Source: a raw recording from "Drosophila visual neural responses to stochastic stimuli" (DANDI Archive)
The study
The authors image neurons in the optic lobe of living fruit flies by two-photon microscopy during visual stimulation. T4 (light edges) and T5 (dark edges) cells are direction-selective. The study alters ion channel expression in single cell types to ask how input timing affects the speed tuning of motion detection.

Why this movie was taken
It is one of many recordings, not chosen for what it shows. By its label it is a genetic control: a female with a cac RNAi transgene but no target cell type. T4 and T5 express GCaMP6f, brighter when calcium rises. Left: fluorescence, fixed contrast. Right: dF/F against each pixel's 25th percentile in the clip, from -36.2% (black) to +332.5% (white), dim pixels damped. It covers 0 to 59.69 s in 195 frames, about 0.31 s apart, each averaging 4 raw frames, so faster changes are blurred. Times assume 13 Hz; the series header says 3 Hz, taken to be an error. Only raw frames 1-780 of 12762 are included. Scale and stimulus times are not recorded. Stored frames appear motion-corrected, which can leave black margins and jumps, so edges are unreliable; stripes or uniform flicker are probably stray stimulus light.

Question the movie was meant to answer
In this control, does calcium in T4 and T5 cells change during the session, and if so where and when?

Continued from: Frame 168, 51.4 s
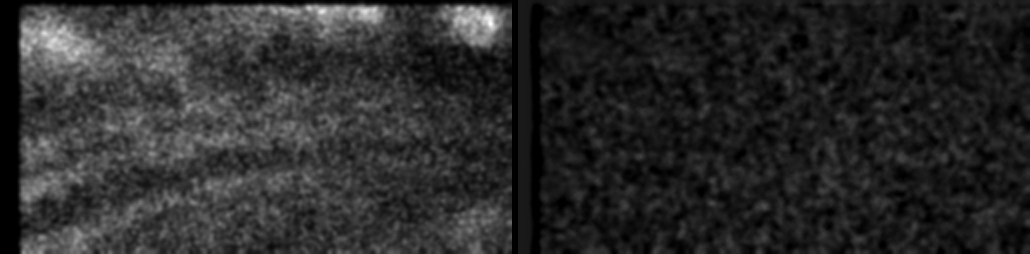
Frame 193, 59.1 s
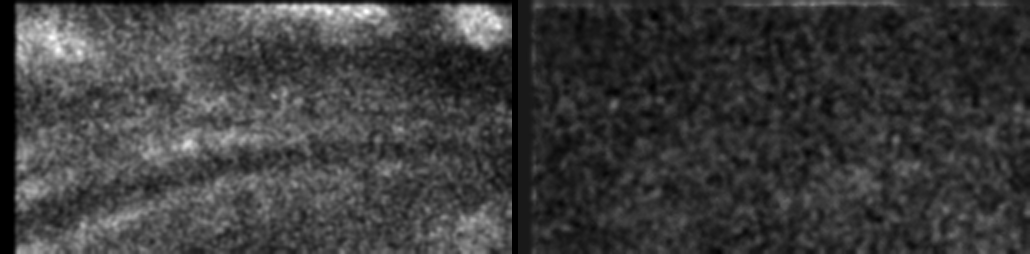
T4 and T5 calcium stays at rest through 57.5 s, extending the quiet period since the second bout to more than twenty seconds. Their bands of resting GCaMP6f fluorescence remain in view and the stray light stays at its dark level, so effective synaptic drive was probably absent.

From about 57.8 s the upper band beside the dark gap begins to rise, reaching about a third above rest at 58.5 s, and a patch below the lower band rises by about a fifth. At 58.5 s the even background also starts to climb, and by 59.1 s it raises dF/F over all the tissue; this part is stray light from a third brightening of the screen. Over the deeper tissue beyond the lower band, dF/F rises further than the uniform light accounts for, so some calcium may be entering there too.

The first sites to respond are nearly those that rose at 8.6-9.5 s, when the screen first brightened. A few T4/T5 processes, probably T4, are therefore likely to be loading calcium weakly as a light edge enters their part of the eye again. The rises are small, so they need to grow to count as a full bout.

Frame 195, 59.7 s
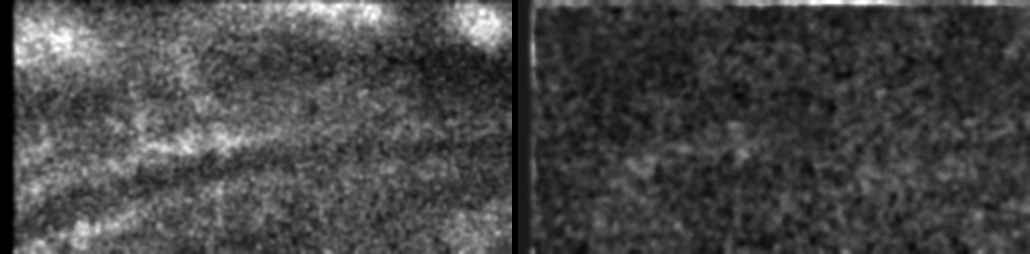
T4/T5 processes in the upper band are loading calcium as the clip ends, probably the start of a third bout. Over the last two frames the band's border beside the dark gap brightens in GCaMP6f fluorescence, and by 59.7 s it is about 40% above rest in dF/F, with a similar rise in the spot across the gap that led the first bout. The deeper tissue beyond the lower band stays about 20% above rest through 59.7 s, beyond what the still-rising stray light adds. The pattern resembles the build-up at 9.8-11.1 s far more than the second bout, so the same sequence of drive may be repeating. The rise survives alignment of the field, so a small shift is a poor explanation.

Over this minute, calcium clearly changed in two local bouts, at about 9.2-16 s and 32.6-36 s, and was rising again from about 58 s. Each began around a brightening of the screen, and neither dimming gave more than a doubtful response. Brief, local, travelling activity fits motion-driven input with about normal cac levels, most likely to T4. Without the stimulus record or knockdown data, the cause and speed tuning cannot be judged.

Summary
T4 and T5 cells compare inputs from neighbouring points in the eye that arrive with different delays. In other work, T4 responds to light edges and T5 to dark ones, preferred motion raises calcium, and four subtypes send axons to four lobula plate layers (PMC5582866). The bands here are probably such layers, seen as axon terminals, though this is unproven.

An even background, additive and alike in all tissue, rises from about 8.6, 33 and 58 s and falls at 20.5-25 and 47-51 s. It follows the same course in three other control flies, so it is stray screen light and gives a rough record of brightening and darkening. Calcium rose weakly from 9.2 s and strongly from 11.1 s in two spots of the upper band, which peaked near 11.7 s. A spot across the dark gap peaked slightly later, then activity passed along the upper band and to a cluster below the lower band, active from 12.9 to about 16 s. A second bout began at 32.6 s in facing stretches of both bands, travelled the opposite way, peaked near 34.5 s and recovered by about 36 s. A third rise began near 58 s and was unfinished at the end. Each recovery probably reflects synaptic drive ending and calcium being cleared.

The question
Yes: T4/T5 calcium changed, locally and transiently. Clear rises occurred at 9.2-16 s and 32.6-36 s, in the two bands flanking the dark gap and, in the first bout, below the lower band; a third was starting from about 58 s. The frames at 11.4-12.9, 13.5-14.5 and 32.9-34.5 s show them best. Frames at 0 and 25.5 s show the resting state; 38.5 s shows cells at rest under a bright screen.

The movie answers where and when clearly for these strong responses, but the question only partly overall. Each bout began around a brightening of the screen, while dimming gave at most a doubtful rise at 45.8-46.8 s. That favours T4, but T4 and T5 carry the same label. Small movements, noise and frame averaging could hide weak events, and only the first minute is included. The exact stimulus and speed tuning cannot be judged.

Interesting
1. Activity travelled along both bands in one direction in the first bout and in the opposite direction in the second. Two light edges moving in opposite directions across the eye's map would explain this. Confidence in the reversal is high; in its cause, moderate. The stimulus log, receptive-field mapping and recordings in darkness would test it.

2. Below the dark gap, the two bouts used different depths: the lower band itself in the second, and mainly a deeper cluster in the later part of the first. These could be layers with different preferred directions. Confidence in the depth difference is moderate to high; in the layer identity, low. Layer-specific labelling and single-direction stimuli would test this.

3. This fly was nearly silent while the screen darkened, although three other control flies responded then. The plane may hold T5 terminals that the dark edge did not suit, or few active T5 cells. Confidence in the silence is moderate to high; in the reason, low. Separate T4 and T5 labelling with dark edges in all directions would decide.

4. The bright patches at the tissue margin never showed a convincing dF/F rise, and one often looks rounded with a dimmer centre. They could be cell bodies, whose nuclei hold little GCaMP, or neurite bundles. Confidence in the missing response is moderate, in their identity low. A z-stack with a nuclear marker would test this.

